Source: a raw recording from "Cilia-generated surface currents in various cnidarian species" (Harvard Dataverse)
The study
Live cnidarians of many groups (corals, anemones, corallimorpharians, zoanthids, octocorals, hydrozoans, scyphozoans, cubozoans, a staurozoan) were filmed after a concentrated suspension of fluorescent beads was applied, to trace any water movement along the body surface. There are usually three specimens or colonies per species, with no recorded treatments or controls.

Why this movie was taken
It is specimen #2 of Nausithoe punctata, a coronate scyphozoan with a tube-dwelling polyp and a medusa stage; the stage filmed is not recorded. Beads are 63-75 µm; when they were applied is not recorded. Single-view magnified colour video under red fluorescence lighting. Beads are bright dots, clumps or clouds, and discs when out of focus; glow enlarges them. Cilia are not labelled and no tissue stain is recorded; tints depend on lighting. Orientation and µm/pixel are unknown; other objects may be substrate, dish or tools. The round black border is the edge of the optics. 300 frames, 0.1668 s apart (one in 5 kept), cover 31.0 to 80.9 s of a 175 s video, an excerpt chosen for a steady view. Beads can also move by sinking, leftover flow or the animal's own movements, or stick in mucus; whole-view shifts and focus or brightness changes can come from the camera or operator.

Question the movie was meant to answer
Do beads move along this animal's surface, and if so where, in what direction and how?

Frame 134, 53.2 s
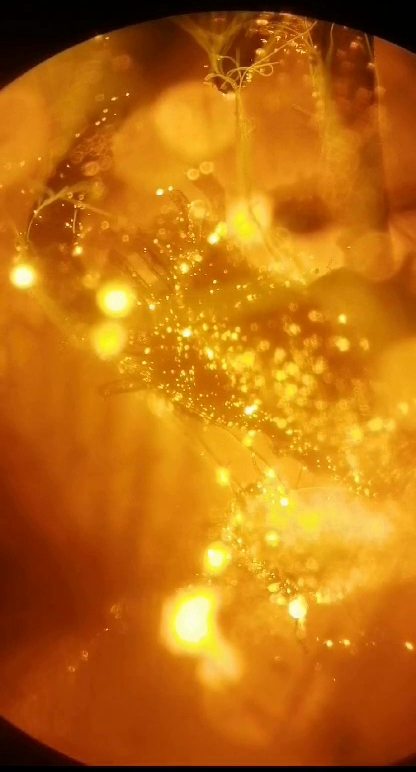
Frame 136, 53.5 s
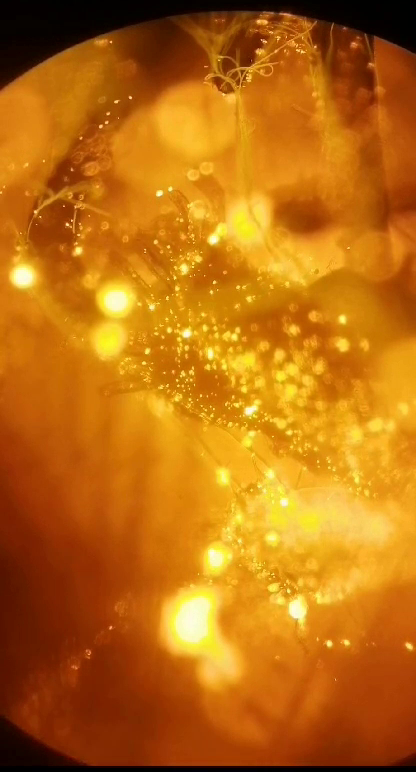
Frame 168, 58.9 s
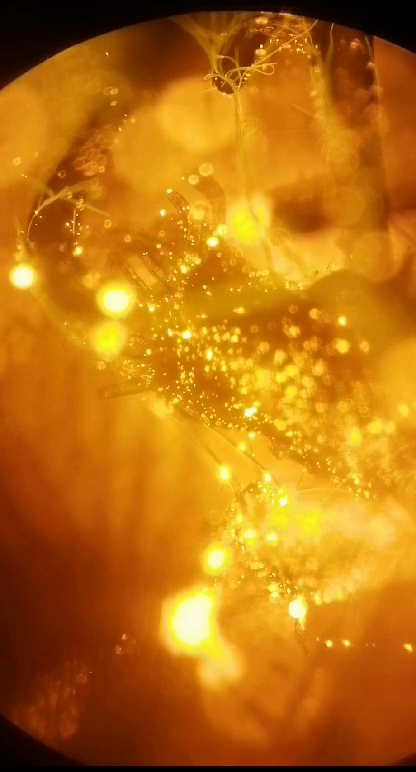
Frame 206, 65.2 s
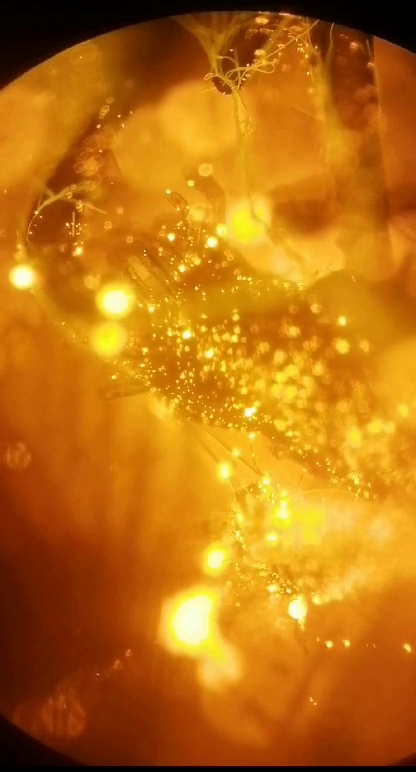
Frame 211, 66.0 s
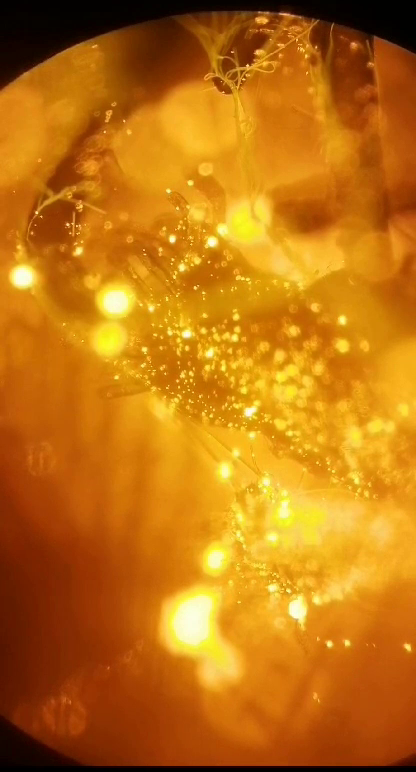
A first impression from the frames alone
Two beads in turn travel tip-to-base along the same motionless tentacle. Frames: one bead leaves the fingertip at about 53-56 s and reaches the tentacle bases by about 80 s. A second approaches the same tip from a neighbouring tentacle at about 69-70 s, reaches it by about 72 s and follows the same course. The tentacle does not bend, and a small bead at the tip stayed behind when the first left. Established knowledge: cilia or mucus can carry particles over cnidarian surfaces toward the mouth, while many tentaculate polyps deliver food by bending tentacles. Inference: a slow surface conveyor without muscle may run on a coronate tentacle. Weak water flow on the same heading remains possible, and contact is not shown.

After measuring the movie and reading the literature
Two beads drift past a tentacle toward crown
In one of three jellyfish-polyp specimens, two plastic beads drifted one after the other past a nearly still tentacle's tip and on toward the tentacle bases, beside it rather than visibly on it, in water moving toward the crown from most sides; what drives that water was not tested.

What could not be tested comes first: whether either bead touches tissue, whether cilia beat, and whether the motion stops on a dead polyp. The inflow described below also failed to appear in one of the other two specimens.

The animal is most likely a Nausithoe polyp (inferred from its look), with finger-like tentacles crowning a bead-strewn body. One granular tentacle keeps a small bead at its tip. A larger bead rolls round this tip, leaves at about 53 s and reaches the tentacle bases by about 76 s. A second comes from the neighbouring tentacle, passes the same tip at about 72 s and heads the same way, unfinished when the excerpt ends. Two of two passages are real, under a steady camera.

The details weaken the idea of a conveyor on the tentacle. The tip twitches about 6 px as bead 1 leaves, then is still. Bead 1 stays two to four bead widths from the tentacle's axis. Bead 2 crosses near the tip and then runs close beside it, 11-18 px from bead 1's course, and blurs to almost three times its width while specks on the shaft stay mostly sharp. That suggests a gap in depth, though one view cannot prove it and brushing contact by bead 2 is not excluded.

Water moving toward the crown fits better. In this movie specks move inward in 5, 4 and 5 of six sectors in three time windows, and 57 large-blob tracks end nearer the crown against 6 farther. One uniform stream or sinking cannot do that. Against this reading, the body-side sector runs outward, a free-fitted single sink barely beats chance, and specks nearest the beads are several times slower than the beads, so local water speed is unknown.

The other specimens do not confirm a general inflow. In specimen 3 one large bead arrives from open water, passes a tentacle tip and slows among the bases, but its specks go mainly down-image and are only 64-68% inward. Specimen 1 shows no inward bias, 47-49%.

The driver is untested. Open-water speed halves over the excerpt, as leftover stirring would. The source paper, filming settled water with near-neutral beads, reports foot-to-tentacle-and-mouth currents in Nausithoe polyps and none in medusae, and calls them ciliary. Tip-to-mouth currents are described there for corals; tip-to-base passage in Nausithoe was not found. Aurelia polyps have ciliated tentacles but feed by bending.

What is left as new is small: in one specimen, two beads passed beside one tentacle from tip toward base. A side view, or arrested cilia, would decide the cause.

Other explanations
1. Ciliary or mucus conveyor on the tentacle (about 0.15). For: tip-to-base course, no bending, bead 2 crossing the tentacle near its tip and then staying within about a tentacle radius plus bead radius, beads faster than nearby specks. Against: bead 1's offset, bead 2's defocus, different courses, no visible contact.
2. Leftover flow or eddies from bead application, no animal part (about 0.4 as driver; overlaps the water-carrier explanation). For: open-water speed falls from 17.9 to about 9 px/s and right of the crown from 4.2 to 1.5 px/s; flow patterns differ among the three specimens. Against: inward motion in 4-5 of 6 sectors in each window of the main movie; Methods say filming began once the water settled. In the two beads' windows the upper-left flow was already level (7.4-9.3 px/s), so 'bead speed holds while open flow falls' cannot be tested.
3. Sinking (about 0.05 in the main movie; more open in specimen 3, where most specks go down-image). Against: lower-left beads go up-image while the two beads go down-image; near-neutral beads.
4. Tissue or camera movement (<0.03): camera steady; tip twitch recovers and is subtracted.
Projection and excerpting: a single view hides depth, so 'along the tentacle' can arise from beads passing in front of or behind it, and the excerpt cuts off bead 2's end. Frame subsampling cannot create the tracks, which advance smoothly by under 1 px per frame.

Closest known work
Nearest: PMC13111671 (opened; passages plus two long sections). Same species and archive, currents toward the mouth in polyps. Left as new: only that, in one specimen, two beads passed beside one tentacle from tip toward base.
PMC4524682 (opened, passages): Aurelia polyp oral tentacles have ciliated epithelium but deliver prey by bending to the mouth; another scyphozoan, no bead transport.
PMC13319206 (not opened; abstract opening only): beating epidermal cilia and flow in black corals; anthozoan.
PMC11867613 (not opened; abstract opening only): simulated, contraction-driven feeding flow in a fossil polyp.

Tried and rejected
Uniform drift in the main movie: rejected by inward motion in 4-5 of 6 sectors. Camera drift: rejected. Single radial sink with free centre: only weakly better than shuffled velocities. Inward flow as a repeat across specimens: not upheld in specimen 1, weak in specimen 3; my first draft overstated this. Matching beads to local water speed: failed, since local specks are slow or stuck and depth is unknown. Fine-detection tracking lost blurred bead 2; larger-scale tracking replaced it. First registration script failed, rerun. A check looked at the wrong, lower-left place.

